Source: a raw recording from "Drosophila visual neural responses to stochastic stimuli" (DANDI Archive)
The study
The authors image neurons of the motion-detection circuit in the optic lobe of living Drosophila during visual stimulation, and alter ion channel expression in single cell types to ask how input timing relates to the speed tuning of the direction-selective T4 (light-edge) and T5 (dark-edge) cells.

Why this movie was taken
It is one of many recordings across genotypes, not picked for its content. By its label (T4T5_GC6f_Mi1) this female is a genetic control: Mi1 driver, no manipulation. T4 and T5 express GCaMP6f (brighter when calcium rises). Left panel: fluorescence, fixed contrast. Right panel: dF/F against each pixel's 25th percentile in the clip, black -43.5%, white +496.8%; dim pixels damped. Clip 0 to 59.69 s, 195 frames, each averaging 4 raw frames (about 0.31 s apart at the stated 13 Hz; a header saying 3 Hz is taken as an error), so faster changes are blurred. Smoothed 1 px, enlarged 2x. Stored frames appear already motion-corrected; 18 raw frames were shifted back, so jumps or black margins may occur. Horizontal stripes or uniform flicker are probably stray stimulus light. Stimulus content and times, scale and orientation are not recorded; no structures are labelled.

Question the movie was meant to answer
Does calcium in T4 and T5 neurons change during this session of visual stimuli in a control fly, and if so where, when and how strongly?

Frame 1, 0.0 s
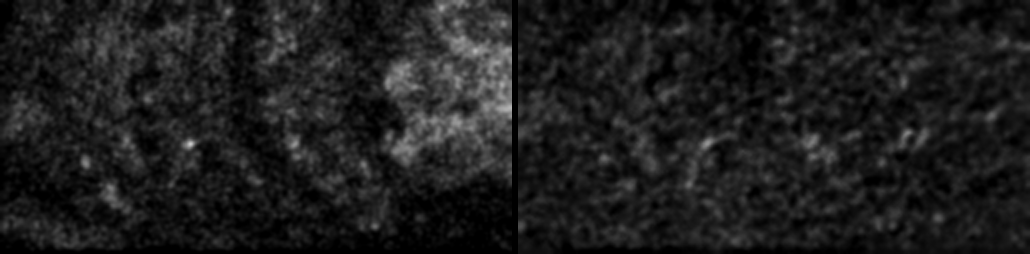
T4 and T5 are the first strongly direction-selective neurons in the fly's motion pathway. From other work, T4 dendrites in the medulla compare inputs from neighbouring columns, including Mi1, to detect moving light edges, while T5 dendrites do the same for dark edges in the lobula. Both send axons to the lobula plate, where four layers each represent one direction. Their inputs arrive with different delays, so depolarization is largest when motion runs the preferred way; calcium then enters through voltage-gated channels and GCaMP6f brightens. The study changes ion channels in single cell types to ask whether input timing sets speed tuning; this fly, with Mi1 unaltered, gives the normal reference.

At this moment most of the population is near its resting calcium level: dF/F is low and grainy nearly everywhere. The strongest baseline fluorescence comes from a dense, lobed mass at one edge of the field, yet it shows little dF/F, so its brightness probably reflects packed GCaMP-expressing arbors or cell bodies rather than activity. One thin, curved process with a brighter swelling is modestly elevated, continuous enough to be a single neurite, perhaps a T4 or T5 axon carrying calcium from recent or spontaneous activity. Without stimulus times, I can't call it a visual response.

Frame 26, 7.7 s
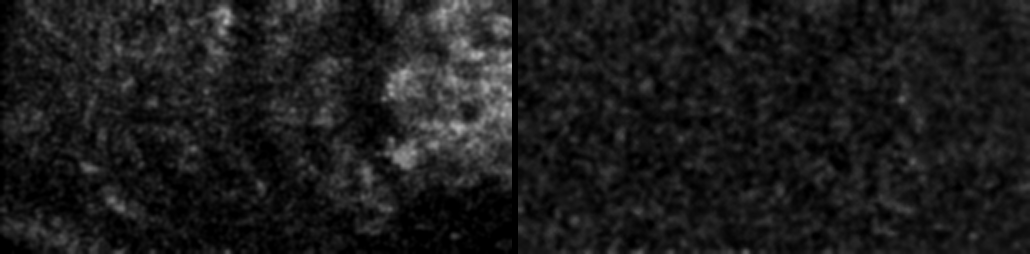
The T4/T5 population settles to resting calcium after a weak, widespread start. From 0.3 to 1.2 s both arbor regions and the fine processes beyond them are about 40% brighter than they are a few seconds later, and this fades by about 2 s. The dense mass hardly changes, so it isn't a simple brightening of the whole image. It could be calcium left from activity before the recording, or a brief response to the recording starting; nothing here separates these.

One compact spot at the field edge, within the arbor region farther from the dense mass, outlasts this. It is bright by 0.6 s, stays up through about 5.2 s, then fades to a dim remnant by 7.7 s. GCaMP6f signals usually decay within about a second once calcium is cleared, so a rise held for seconds would need continued calcium entry, probably through repeated or sustained depolarization of one terminal or a few. Slow drift of a bright bouton through the focal plane could look the same.

The curved neurite I noted at 0.0 s is gone by the next frame, when the whole brain settles slightly in position, so it may have been tissue movement rather than activity.

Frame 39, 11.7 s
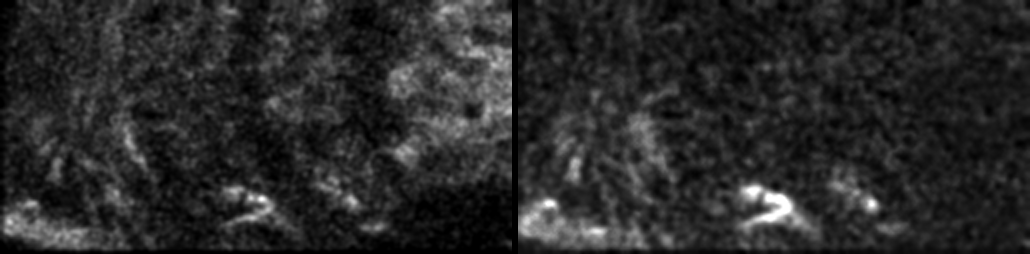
Small groups of T4/T5 neurites now leave rest and raise calcium in turn. At 8.9-9.2 s, patches brighten in the arbors beside the dense mass and at sites in the neighbouring band. By 9.8 s a short oblique process and fine streaks across the field have joined them. Activity then narrows to a cluster at the arbor's tip (10.5 s) and two spots at the field edge (11.1 s). At 11.7 s a hairpin-shaped neurite gives the strongest rise so far, while a strip in the far corner and fine processes above it also brighten.

Most sites last under about a second, fitting brief calcium entry followed by clearance. T4 and T5 are retinotopic, so changing sites could mean contrast edges crossing different columns. The empty region outside the tissue supports this: it brightens steadily from about 9 s, probably stray light from a brightening display. A bright edge moving in would drive T4, which responds to brightness increments (PMC5582866). The dense mass stays in place with little dF/F, arguing against a large sideways shift, though not focal drift. Brief neurite signals like these make activity plausible again for the 0.0 s neurite, which I had leaned toward calling movement.

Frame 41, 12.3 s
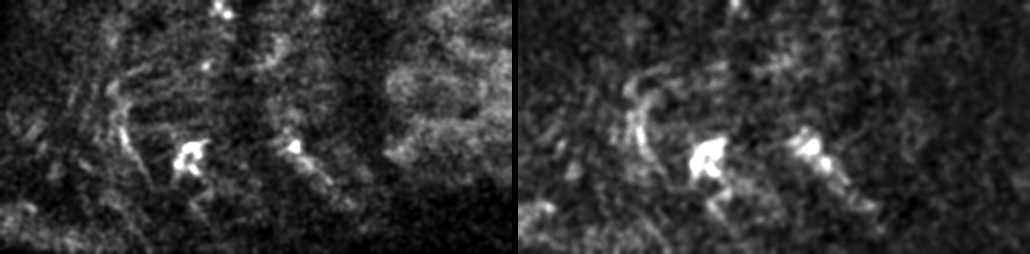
T4/T5 activity now moves through the arbors in an ordered way, with calcium rising at successive sites along two parallel bands. In the first, the hairpin neurite dims as a beaded stretch beside it lights up at 12.0 s, and by 12.3 s the strongest signal is a compact, ring-like tuft farther along, with the hairpin's site nearly dark. In the neighbouring band the peak shifts the same way over the same 0.6 s, leaving a fainter tail that fits calcium still being cleared.

Because the dense mass stays put, sideways tissue movement is unlikely, though focal drift could still contribute. Paired shifts are what a contrast edge crossing successive columns would produce in two retinotopic arbor layers, perhaps lobula plate layers or separate T4 and T5 arbors. This strengthens my earlier guess, but stimulus times are still missing. A long curved process and its fine branches also brighten, probably axons carrying calcium, while the corner strip fades.

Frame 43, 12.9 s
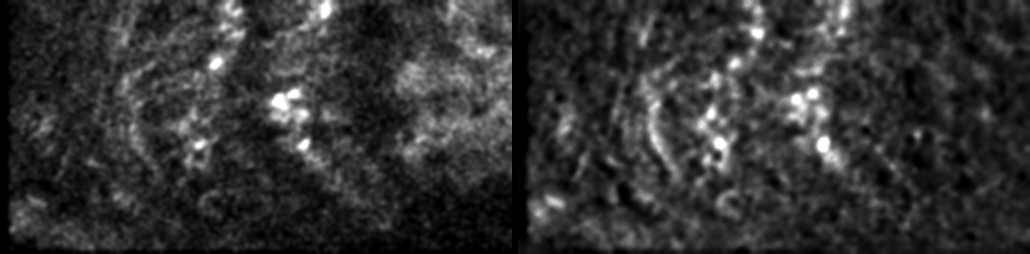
The calcium rise in T4/T5 arbors keeps advancing along both bands in the same direction, and it now breaks into small bouton-like spots. In the first band the ring-like tuft shrinks to a compact remnant by 12.6 s, and by 12.9 s a string of puncta leads on from it. In the neighbouring band the old peak fades with its tail as a cluster just ahead becomes the brightest site. This handover fits a contrast edge crossing successive retinotopic columns, each terminal brightening and then clearing its calcium.

The farther stretches of both bands brighten at the same time, and one of those sites was already lit at 12.3 s, so this isn't a single front. Several edges in a patterned stimulus could probably do this.

My earlier point that the tissue stays put needs softening: the dense mass and the long curved process both shift slightly here, so speckle and edge brightening in dF/F, including part of that process's signal, may be misalignment. The new clusters are also bright in raw fluorescence and farther away than this shift could explain.

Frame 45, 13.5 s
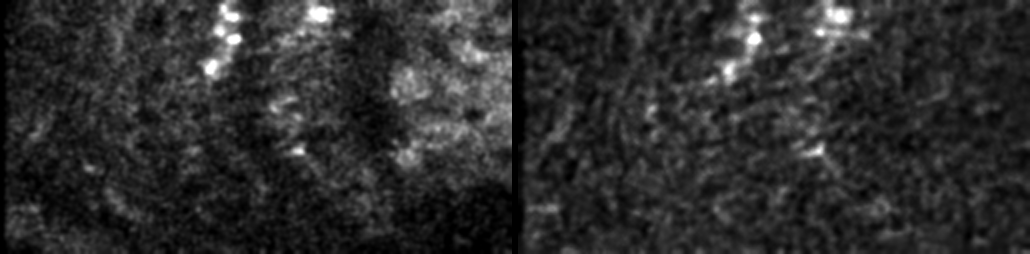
T4/T5 activity now gathers at the leading stretches of both bands, while the sites behind them clear calcium. In the first band, the rear puncta are faint by 13.2 s and nearly gone by 13.5 s, as the bouton chain ahead stays bright and strengthens in raw fluorescence. In the neighbouring band the 12.9 s cluster fades over the same 0.6 s, a plausible rate for GCaMP6f once calcium entry stops, and a patch at the field edge grows.

This still fits contrast edges crossing retinotopic columns, but less neatly. The leading boutons hold their place rather than passing activity on, suggesting continued or repeated depolarization there, and one rear spot in the second band outlasts the cluster ahead of it. Different terminals probably have different input strength or timing, so my 12.9 s handover was too tidy.

The dense mass now responds too: a few rounded profiles within it, the clearest with a dark centre, are about 50% brighter at 13.2 s while neighbours stay flat. They are probably T4/T5 cell bodies with GCaMP excluded from the nucleus, their calcium rising as their terminals fire. From other work, these cell bodies lie in the lobula plate cortex (PMC6797552), so the bands beside them are probably lobula plate terminals.

The long curved process fades with the widespread speckle, making misalignment or focal shift a likelier source for much of its signal.

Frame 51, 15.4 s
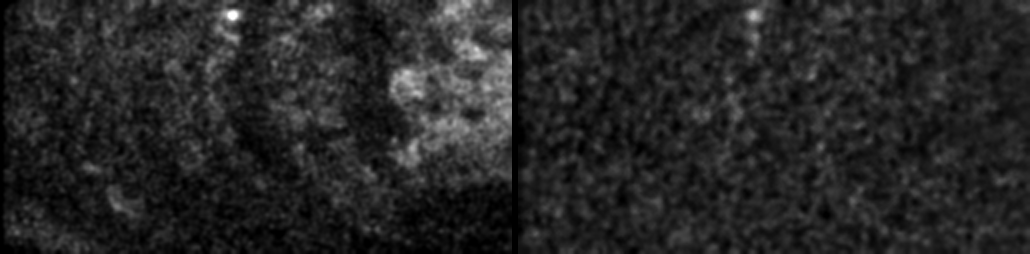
T4/T5 activity dies away over this interval and most arbors return to resting calcium. The second band clears first: its rear spot weakens steadily, and its field-edge patch, still strong at 13.8 s, is nearly gone by 14.8 s. In the first band the boutons go quiet from back to front. The rearmost dims from 13.8 s and is lost by 14.8 s, while the leading bouton at the field edge stays strong through 14.8 s and keeps only a modest dF/F at 15.4 s.

That order softens my 13.5 s view that these boutons simply hold their place: they shut off in the direction of the earlier advance, fitting an edge moving on, perhaps to columns outside the field. Light in the empty region stays high, as it would if a bright edge had passed and left the display bright. The leading bouton outlasts GCaMP6f's usual decay, so calcium entry probably tapered there. It lies where the spot held calcium in the first seconds, so one terminal may be prone to long responses. Its raw fluorescence remains bright despite weak dF/F, suggesting a high baseline, through dense GCaMP or raised resting calcium.

The brightest cell body in the dense mass stays about 55-60% up until near 15 s and then declines, more slowly than most terminals.

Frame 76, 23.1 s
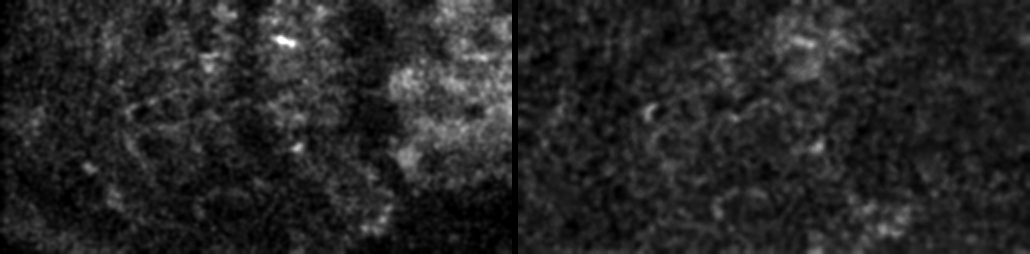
T4/T5 neurons rest for several seconds, then become active again at scattered sites. The leading bouton loses its remaining dF/F by 16.6 s, and its raw fluorescence sinks into the background by 19.1 s. That weakens my 15.4 s idea of a high baseline there: lingering calcium or a slow focal shift fits better.

From 16.6 to 19.1 s calcium stays near rest, as expected if no effective motion is driving these cells, though a stimulus they don't prefer would look the same. Faint streaks appear at 20.6 s, and by 21.8 s a patch in the second band brightens. By 23.1 s it holds a short, intense process within a diffuse halo, probably one strongly active terminal among weaker neighbours. The arbor tip near the dense mass, a small bouton and a hooked neurite in the neighbouring arbors are also raised.

These sites show no clear sweep, so several columns may be driven at once. Some fine curved outlines could be focal shift, but the second band's build-up looks like real calcium entry.

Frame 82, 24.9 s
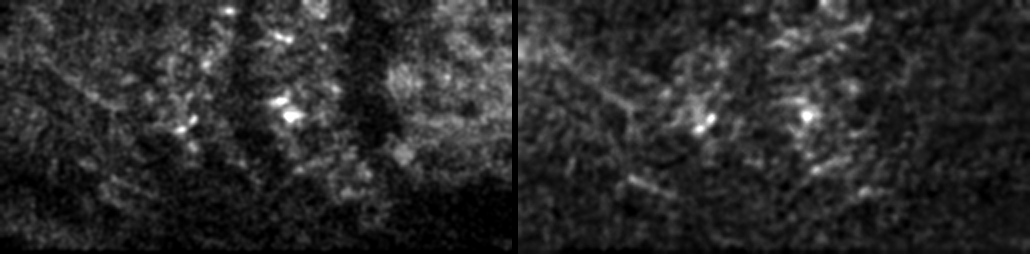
T4/T5 arbors carry a clear travelling calcium rise again. Starting at the arbor tip beside the dense mass, the strongest signal in that band passes from a hooked neurite (23.4 s) to a compact patch (23.7 s), then deeper into the band as a broad cluster that peaks around 24.3 s. By 24.9 s a single bouton-like site farther along leads, and the tip is nearly dark, its calcium largely cleared. This stepwise order fits a contrast edge crossing successive retinotopic columns. My 23.1 s view that there was no sweep needs revising: the raised tip was probably its start.

The neighbouring band takes part less evenly. A compact site at its lower end, near the tip, lights at 23.4 s, the band then stays weak, and a bright pair of puncta appears at 24.9 s level with the leading site, recalling the paired bands at 12 s. The field-edge patch ahead stays raised throughout, so more than one edge, or sustained drive there, is likely.

Light in the empty region now falls, the opposite of 9-13 s. A dark edge would do this and would favour T5, which responds to brightness decrements (PMC5582866). A straight process far from the sweep brightens from 24.0 s, perhaps an axon, though it and the fine streaks nearby could reflect focal shift.

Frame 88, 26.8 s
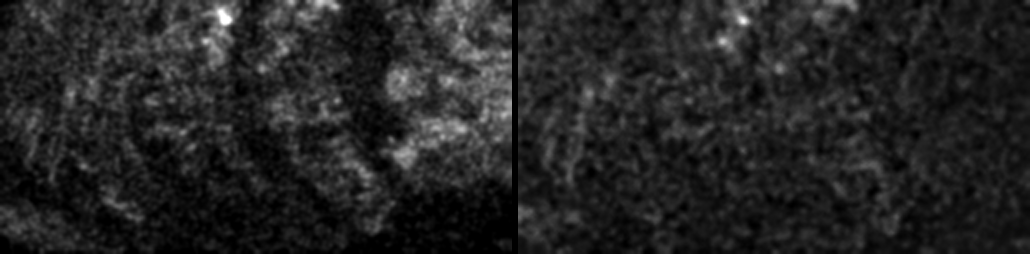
The calcium rise in the T4/T5 arbors completes its sweep, with both bands now handing activity on nearly side by side. The paired sites of 24.9 s spread into weaker clusters by 25.2 s and diffuse patches by 25.5 s. By 25.8 s the strongest dF/F lies well ahead in both bands, near the field edge, while the stretches behind clear toward rest. This matched timing fits one contrast edge crossing retinotopic columns represented in both bands, with the lag at 24.9 s now largely closed. Light in the empty region is back at its early low level by 25.8 s, as if a dark edge had finished crossing the display.

The bands then diverge: the one nearer the dense mass mostly fades, while the other keeps two compact spots raised through 26.8 s, one very bright in raw fluorescence. Calcium entry probably continues in a few terminals there, as at the field edge around 14 s; the brighter spot is the same site.

The dense mass keeps its pattern and position through this handover, so a large focal or sideways shift is unlikely and the advance looks real. The straight process is gone and curved ones appear in its place; without boutons to follow along them, their activity stays uncertain.

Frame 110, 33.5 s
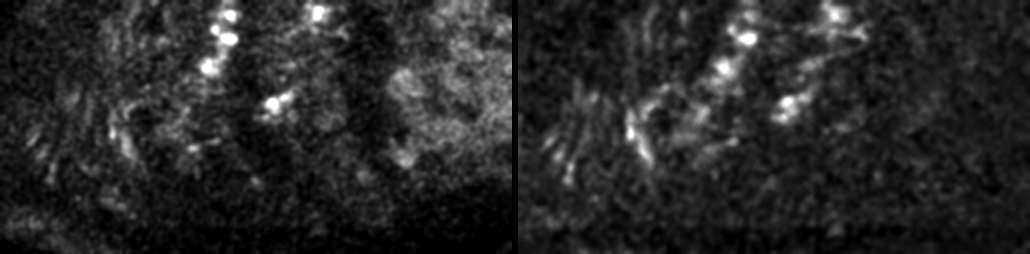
T4/T5 neurons finish clearing calcium, rest for a few seconds, then begin a third sweep, this time inward from the field edge. The second of the two persistent spots outlasts the first. It stays raised at the field edge through 28.9 s, weakens by 30.2 s and has almost no dF/F by 31.4 s, probably because calcium entry tapers off in that terminal. At 32.3 s only a faint patch near the arbor tip stands out, too weak to be the start of what follows.

At 32.6 s boutons at the field edge of the band farther from the dense mass light up abruptly. By 33.2 s a string of intense boutons runs deeper along that band, and the neighbour's field-edge site has joined. At 33.5 s a compact cluster lights deeper in the neighbour. This order is opposite to the sweeps near 12 and 24 s and fits an edge crossing columns the other way. Light in the empty region climbs again, as in the first episode, so this is probably another bright edge driving T4.

A curved neurite and parallel fine processes brighten too, perhaps axons. A cell body in the dense mass that responded at 13 s is up by about a third at 33.5 s, which supports real activity in these cells rather than a change of focus.

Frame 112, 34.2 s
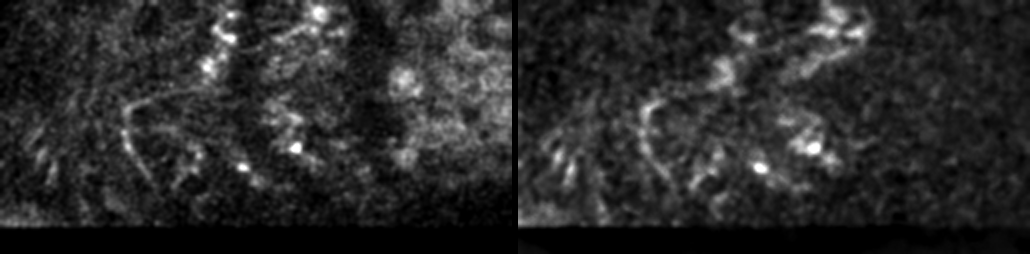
T4/T5 activity keeps moving inward: as terminals near the start of the sweep clear calcium, others light up farther from the field edge. In the band nearer the dense mass, the compact cluster splits into lobes by 33.8 s. By 34.2 s it is faint, while a bouton closer to the band's tip and a separate one between the bands become the brightest sites. The other band's boutons dim in dF/F but keep their positions, so sideways movement doesn't explain the new peaks. These steps continue the order begun at 32.6 s, so an edge crossing columns opposite to the earlier sweeps is now well supported. The field-edge site stays active and gains side branches, however, so some terminals keep being driven behind the front.

The responding cell body in the dense mass is now about 60% above rest, and the mass otherwise keeps its pattern.

The curved neurite now reads as one thin process continuing toward the farther band's boutons, probably an axon feeding them. The brain jumps sideways at 33.8 s and is realigned, losing a strip of tissue past the tip. The neurite's altered shape, and perhaps part of the isolated bouton's sudden appearance, may come from that movement rather than calcium.

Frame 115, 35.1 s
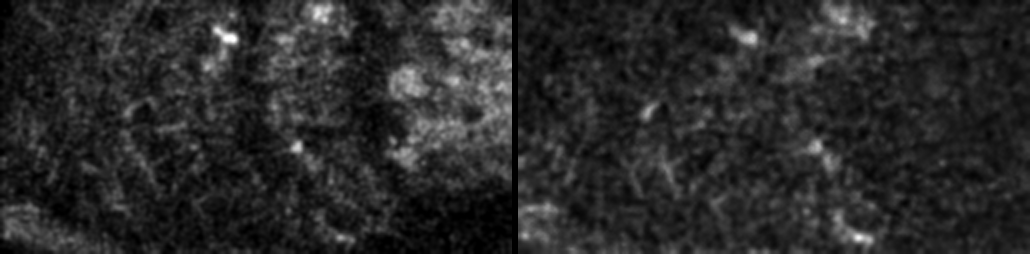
T4/T5 calcium now shifts toward the arbor tip in the band nearer the dense mass, then falls in most terminals. The bouton that led at 34.2 s stays bright at 34.5 s while its tipward neighbour and a new site near the tip light up. By 34.8 s that site and another beside it are the strongest, and by 35.1 s a small hook still nearer the tip leads as the rest clear. These steps complete the inward sweep, fitting an edge crossing columns opposite to the earlier sweeps. But the hook lay partly outside the imaged area before 35.1 s, so its onset is unknown.

The other band follows only weakly. Fine beaded branches light in its deeper part at 34.5-34.8 s while its bright boutons dim; one near the field edge then brightens again at 35.1 s, probably through renewed calcium entry.

The isolated bouton disappears within one frame, fast for GCaMP6f, and the curved neurite breaks into fragments. The brain was still displaced until 34.8 s, so both favour tissue movement over activity there.

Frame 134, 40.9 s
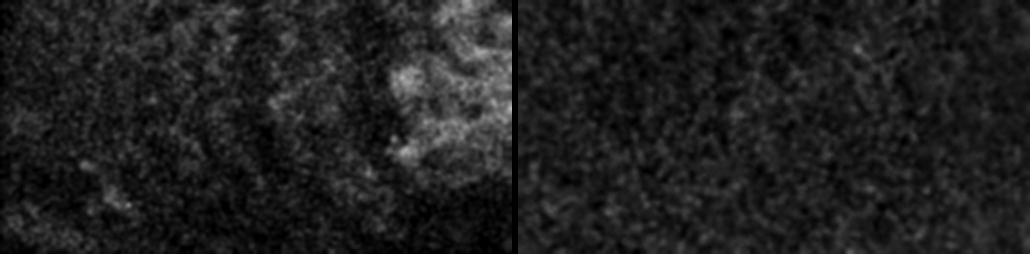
T4/T5 neurons wind down this third episode, and by 39.1 s both bands are back near resting calcium and stay there through 40.9 s. The tip hook that led at 35.1 s is dark by 36.0 s. Activity then reappears as smaller, scattered sites in both bands, including a short curved process in the band nearer the dense mass that is still raised at 36.9 s. This ends the tidy reversed sweep: several columns are probably driven weakly or out of step.

One bouton in that band stays raised through 38.2 s, when only it and a diffuse halo nearer the field edge remain. Several seconds of signal imply repeated calcium entry rather than one decaying transient.

The hooked part of the curved neurite keeps its place through 36.9 s and fades with the boutons, so my focal reading was too strong; some of its signal may be calcium. Focus still matters, because a process in the far corner emerges in raw fluorescence with almost no dF/F.

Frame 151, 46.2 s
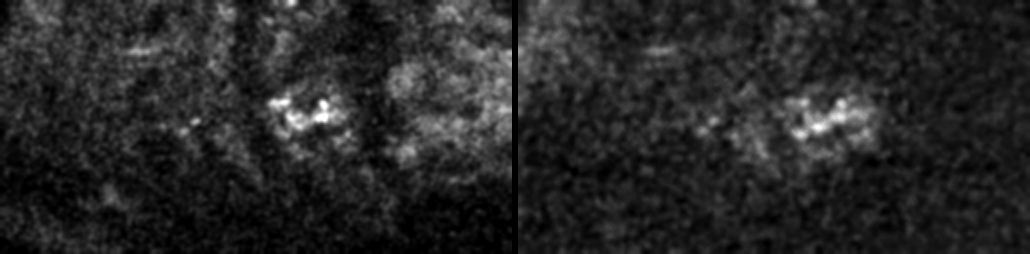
T4/T5 neurons rest for about five seconds, then enter a fourth episode that moves inward from the field edge. Calcium stays near baseline through 44.3 s, apart from weak streaks at 42.8 s. At 44.9-45.2 s field-edge sites in both bands are raised, with fine branching processes leading from one. By 45.8 s the field edge has faded and a compact pair of sites leads deeper in the band nearer the dense mass; by 46.2 s this has grown into a lobed cluster, with weaker sites beside it in the other band. This stepwise order fits an edge crossing columns in the reversed direction seen at 32.6-35.1 s.

Episodes now begin roughly every 12 s (near 9, 21, 33 and 45 s). Light in the empty region follows them: it rose with the first and third, and fell with the second as it does now. That pairing strengthens the case for timed visual stimulation, with bright and dark edges alternating; this episode is probably a dark edge driving T5.

The cluster lights up within arbor already faintly visible at rest, supporting real calcium entry. The dense mass keeps its pattern, so focus has not changed much. The diffuse glow in the far corner rises and fades with the sweep and may be activity there, though it has no clear structure.

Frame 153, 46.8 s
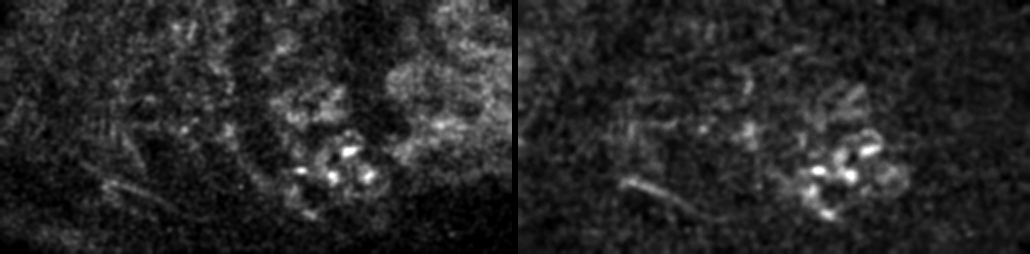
T4/T5 calcium sweeps on toward the arbor tip in the band nearer the dense mass. The lobed cluster that led at 46.2 s dims to weak strips by 46.5 s, while elongated sites and a compact bouton light up tipward of it. By 46.8 s the old cluster has little dF/F, and further boutons near the tip are bright. This strengthens the reversed-direction reading: an edge probably crosses successive retinotopic columns opposite to the sweeps near 12 and 24 s.

Two of the new boutons keep their positions from 46.5 to 46.8 s, and the old cluster's arbor stays faintly visible in raw fluorescence, so tissue movement doesn't explain the handover. A diffuse strip in the other band brightens toward the tip at 46.5 s, then fades, a weaker parallel response.

A group of cell bodies in the dense mass, different from the one that responded in the first and third episodes, is up by over a third at 46.8 s. Different T4/T5 cells are therefore active now, as expected if bright and dark edges recruit T4 and T5 in turn.

A long, straight process far from the sweep also brightens, perhaps an axon, but the fine parallel streaks near it make motion or focal shift equally plausible.

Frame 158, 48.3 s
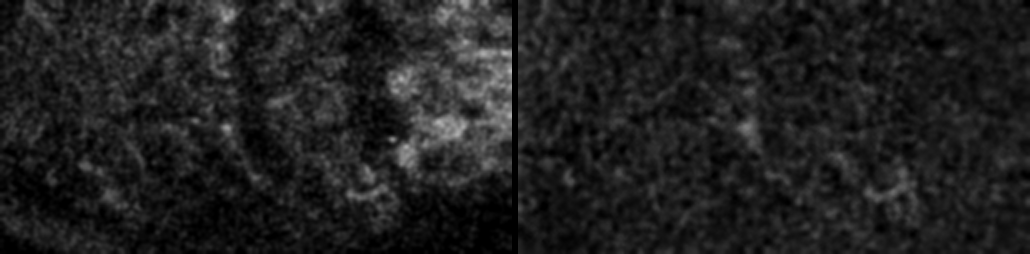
The T4/T5 arbors finish the reversed sweep and clear most of their calcium within about a second and a half. The boutons that led at 46.8 s drop sharply by 47.1 s, leaving weaker puncta. What signal remains then concentrates at the tip's outer rim, where a curved process and small spots outlast the rest at 47.4-47.7 s, and only a faint hook persists at 48.3 s. Clearing from the deeper arbor toward the tip fits an edge crossing the last columns represented in this plane, as the tip hook did at 35.1 s. Light in the empty region reaches its low level by about 48 s, as if a dark edge had finished crossing.

The other band responds separately: one compact site strengthens at 47.1 s, holds through 47.7 s and is weak by 48.3 s, probably a terminal with its own input timing.

The dense mass changes its look mainly because its second group of cell bodies peaks about 40% above rest near 47.4 s, outlasting the bright boutons. The initial drop of the boutons is fast even for GCaMP6f, so slight tissue movement may exaggerate it. The straight process breaks up within a frame, making movement likelier than axonal calcium there.

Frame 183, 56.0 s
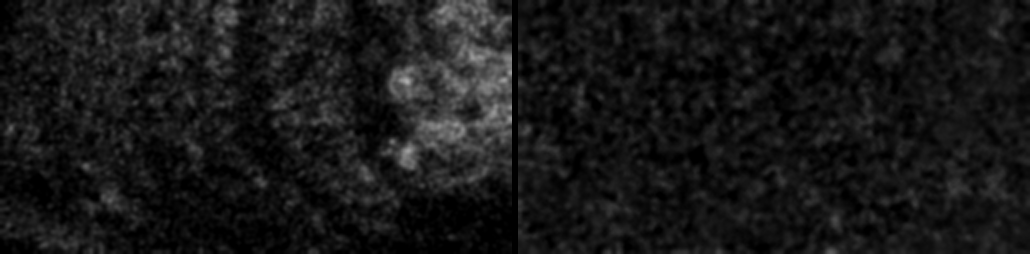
The T4/T5 neurons clear the last calcium of the fourth episode slowly and then stay at rest. The tip hook spreads into a weak, diffuse patch at 49.5 s, still visible in raw fluorescence, and is almost gone by 50.8 s. In the other band, the compact site has faded by 49.5 s, when a small spot nearer the field edge is raised until about 50.2 s. At 51.1-51.4 s a short row of puncta lights weakly in the same band. Both bands together stay about a quarter above their later resting level until roughly 51.5 s, so low calcium entry probably lingers in many arbors after the sweep, and clearance took longer than my 48.3 s note implied.

A short process far from both bands brightens at 49.5 s, then gives way to fine parallel streaks at 50.8 s. These are perhaps axons, but with only weak boutons active, focal shift is as likely as calcium.

From 52.3 to 56.0 s no site rises clearly above the grain, while the dense mass stays bright, so the quiet isn't a loss of signal. Light in the empty region stays low and steady, so the display is probably unchanging. This rest fits the roughly 12 s rhythm, which would put the next episode near 57 s, though a non-preferred stimulus could also leave these cells silent.

